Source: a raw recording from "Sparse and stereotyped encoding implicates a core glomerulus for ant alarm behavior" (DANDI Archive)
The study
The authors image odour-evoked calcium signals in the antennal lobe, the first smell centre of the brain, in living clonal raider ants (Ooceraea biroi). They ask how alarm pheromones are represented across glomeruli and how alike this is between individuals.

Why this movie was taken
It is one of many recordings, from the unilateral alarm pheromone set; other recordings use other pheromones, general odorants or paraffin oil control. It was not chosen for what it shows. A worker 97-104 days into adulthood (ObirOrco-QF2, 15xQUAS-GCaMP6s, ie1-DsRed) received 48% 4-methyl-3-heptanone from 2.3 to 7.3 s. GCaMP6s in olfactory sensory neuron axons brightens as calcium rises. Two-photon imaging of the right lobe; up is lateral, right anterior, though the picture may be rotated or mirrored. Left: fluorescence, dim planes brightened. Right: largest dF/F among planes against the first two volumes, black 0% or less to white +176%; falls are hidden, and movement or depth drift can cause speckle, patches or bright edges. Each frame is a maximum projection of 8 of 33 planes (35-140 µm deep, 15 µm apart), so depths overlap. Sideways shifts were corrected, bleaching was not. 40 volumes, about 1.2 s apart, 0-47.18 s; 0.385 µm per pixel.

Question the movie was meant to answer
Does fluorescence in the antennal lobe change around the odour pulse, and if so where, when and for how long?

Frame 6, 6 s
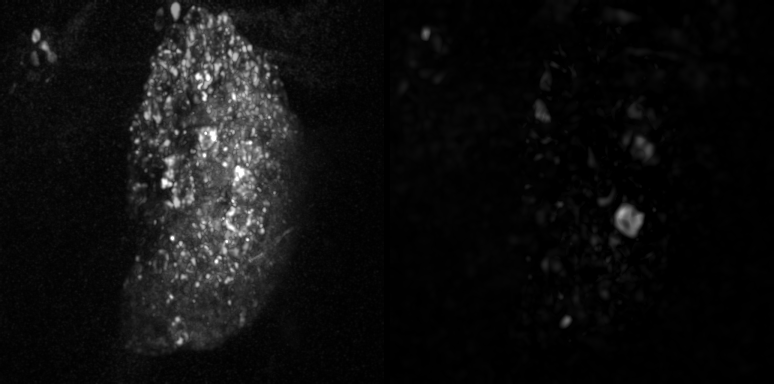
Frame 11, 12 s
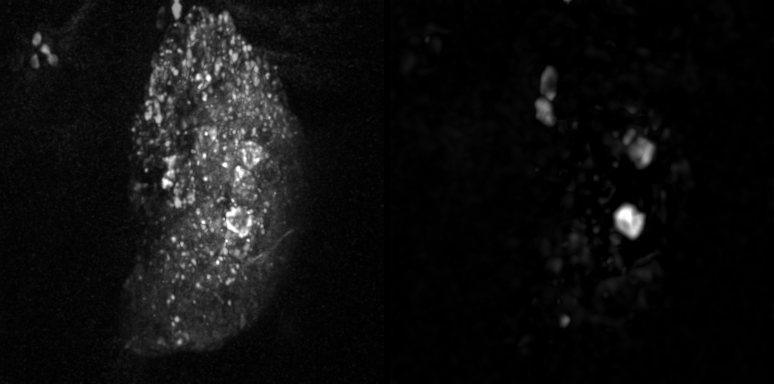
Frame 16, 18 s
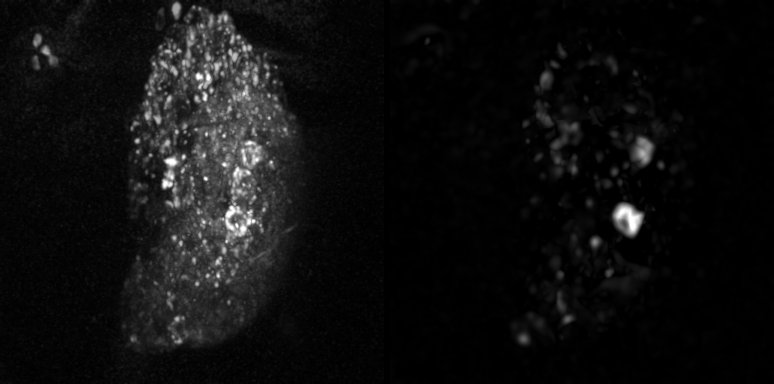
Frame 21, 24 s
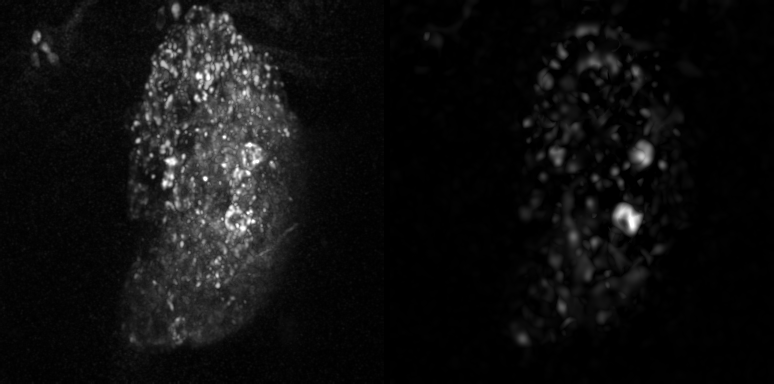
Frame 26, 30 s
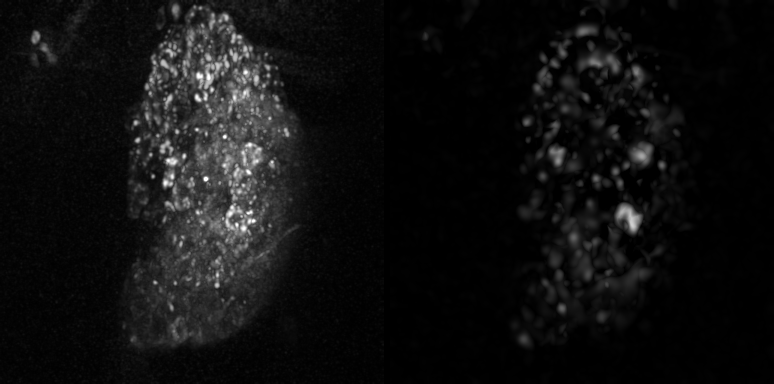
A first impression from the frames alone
Two glomeruli stay loaded with calcium long after the pulse and decay on different schedules. Seen: the main site rises past the nominal 7.3 s offset, holds to about 18 s, then fades steadily. The second site keeps rising to about 22-25 s and still holds at 44-45 s, when the main site is nearly gone, so their rank order reverses. Established: GCaMP6s decay takes seconds at most, so the indicator alone cannot give a tail of about 35 s. Inference: a shared lingering odour would need receptors of different sensitivity to give different tails. Other options are slow receptor closing, persistent firing, or site-specific presynaptic inhibition by local neurons. The changing balance could carry information about time since exposure to alarm pheromone. Late movement makes the amplitudes uncertain.

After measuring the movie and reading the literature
Ant alarm-smell signals fade over half a minute
After a 5-second puff of alarm pheromone, two smell-processing spots in one ant's brain stayed bright for tens of seconds and one began to fade earlier than the other in both of two trials, but a later swap in which is brighter depends on how the picture is made and cannot be separated from tissue drift.

What could not be tested comes first. There was no paraffin movie, odour measurement or full stack, so the cause of the tail is open. The late rank reversal was tested and failed.

The antennal lobe of this ant answers a 5 s puff of 4-methyl-3-heptanone with a few discrete glomeruli. The brightest (G1) jumps between 4.8 and 6.0 s, peaks at 10.9 s near 149% and falls slowly, still 87% at 30 s and 44% at 45 s. A second, nearer the tip (G2), reaches 72% by 10.9 s and keeps a plateau to about 29 s. Both stand well above 150 other lobe patches until about 30 s.

The long tail is common: 5 of 6 movies, 3 ants, half-decay 24-35 s in the mid-lobe glomerulus. The sixth, a 3% trial of another compound in another ant, has no clear pulse-locked response.

Different schedules are supported only early and only in one ant. From 8.5-16 s to 18-23 s G1 drops to 0.82 of its level while G2 is at 1.15; in the second trial the values are 0.72 and 0.92. Fluorescence agrees, and the order holds in every valid ROI variant of both trials. Drift has begun by then (texture correlation about 0.7), so this is likely, not proven.

The late reversal does not stand. At 45 s the values are 51% and 44%, and equal at 47 s. The repeat shows it in 6 of 45 ROI variants. After normalisation the dF/F panel says G2 lasts longer (45 of 45) and the fluorescence panel says it does not (1 of 45), in both trials alike. Both panels are maxima over 8 of 33 planes without depth correction, texture correlation falls to 0.41 and unrelated patches reach 34-40%. Projection plus drift could produce the late order, but not the glomerulus-shaped responses at 6-25 s.

Cause is inference. The indicator alone is too fast (established knowledge). Trigger at 3 s plus a 3 s delay would put odour at about 6-11 s, when signals rise and peak, although G2 stirs at 4.8 s. Lingering concentrated ketone read by receptors of different sensitivity is my first choice; slow receptor closing or calcium handling remain open.

The source paper could not be read. The nearest opened paper, PMC11265976, plots per-glomerulus time courses including earlier 90-day-old ants, and reports slow decline only for another odour. Glomerulus-specific prolonged axonal calcium is known in flies. What is left as new is an early decay difference in 2 trials of 1 ant; a time-since-exposure code is unsupported.

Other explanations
1. Depth drift plus the maximum across planes. For: texture correlation falls to 0.41, background patches rise to 34-40%, and the panels give opposite late order, 45 of 45 against 1 of 45. Against as a full account: it does not make the 6-25 s responses, and the early difference holds in both panels of both trials. About 80% for the late reversal, about 5% for the tail.
2. Slow receptor closing or continued firing that differs by receptor. For: stimulus-outlasting receptor-axon calcium is known in flies. Against: there, positive responses mostly reached baseline within a 20 s recording. Not separable here from lingering odour. About 25% as cause of the tail.
3. Slow axonal calcium handling or local presynaptic inhibition. For: fly axon calcium does not follow firing adaptation. Not tested here. About 12%.
4. Indicator kinetics. GCaMP6s decays in seconds at most (established knowledge), so alone it cannot give a 24-36 s half-decay; saturation could flatten peaks. About 3%.
5. Display clipping. Up to 133 clipped pixels, but unclipped pixels show the same tail and the same early difference. Contributes only.
6. Bleaching. Mean lobe brightness falls about 7% and cannot make a positive tail.

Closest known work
Nearest: PMC11265976 (opened). Same lab, ant line, method and pheromone; plots per-glomerulus time courses and states one change in timing, slower decline of the 3-hexanone response in PGb of old ants. Left as new: only the earlier decline of G1 than G2 to 4-methyl-3-heptanone in 2 of 2 trials of one ant, as far as the passages read show.
PMC5960692 (opened): fly receptor axons have on, off and prolonged responses by odour and glomerulus, and the pattern changes after offset under photoionisation-checked pulses. Same: outlasting axonal calcium with a changing balance between glomeruli. Differs: fly, 10 s general odours, mostly back to baseline within 20 s.
PMC6581506 (opened): fly receptor-axon calcium is sustained where firing adapts, with response speed differing among glomeruli; concerns ongoing stimulation.
PMC3499765 (opened): fly receptor types differ in spiking dynamics on short time scales.
PMC13733831 (opened, abstract only): spontaneous activity in pupae of this ant; not odour tails.

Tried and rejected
Rejected: the rank reversal as robust (34 of 45 ROI variants here, 6 of 45 in the repeat; normalised late order 45 of 45 in dF/F but 1 of 45 in fluorescence here, and 45 of 45 against 0 of 45 in the repeat). Rejected: G2 rising steadily to 22-25 s. Rejected as full explanations: clipping and bleaching. Rejected before about 30 s: a lobe-wide drift signal (95th percentile of other patches at most 24%).
Measurements against my reading: texture correlation is already 0.72 by frame 18 here and as low as 0.42 by frame 11 in 16003815, so even the early difference is not drift-free; G1 is clipped, so its true peak is unknown; dF/F panel normalised values do favour a slower G2 to the end in both trials; some sites in two other ants stay at 127-134% to 45 s (15992298 and 15997314), either longer tails or drift.
Not usable: 16000779 as a clean negative (other ant, odour and dose); G2 in other ants; true 3D registration (only 8-plane projections exist).

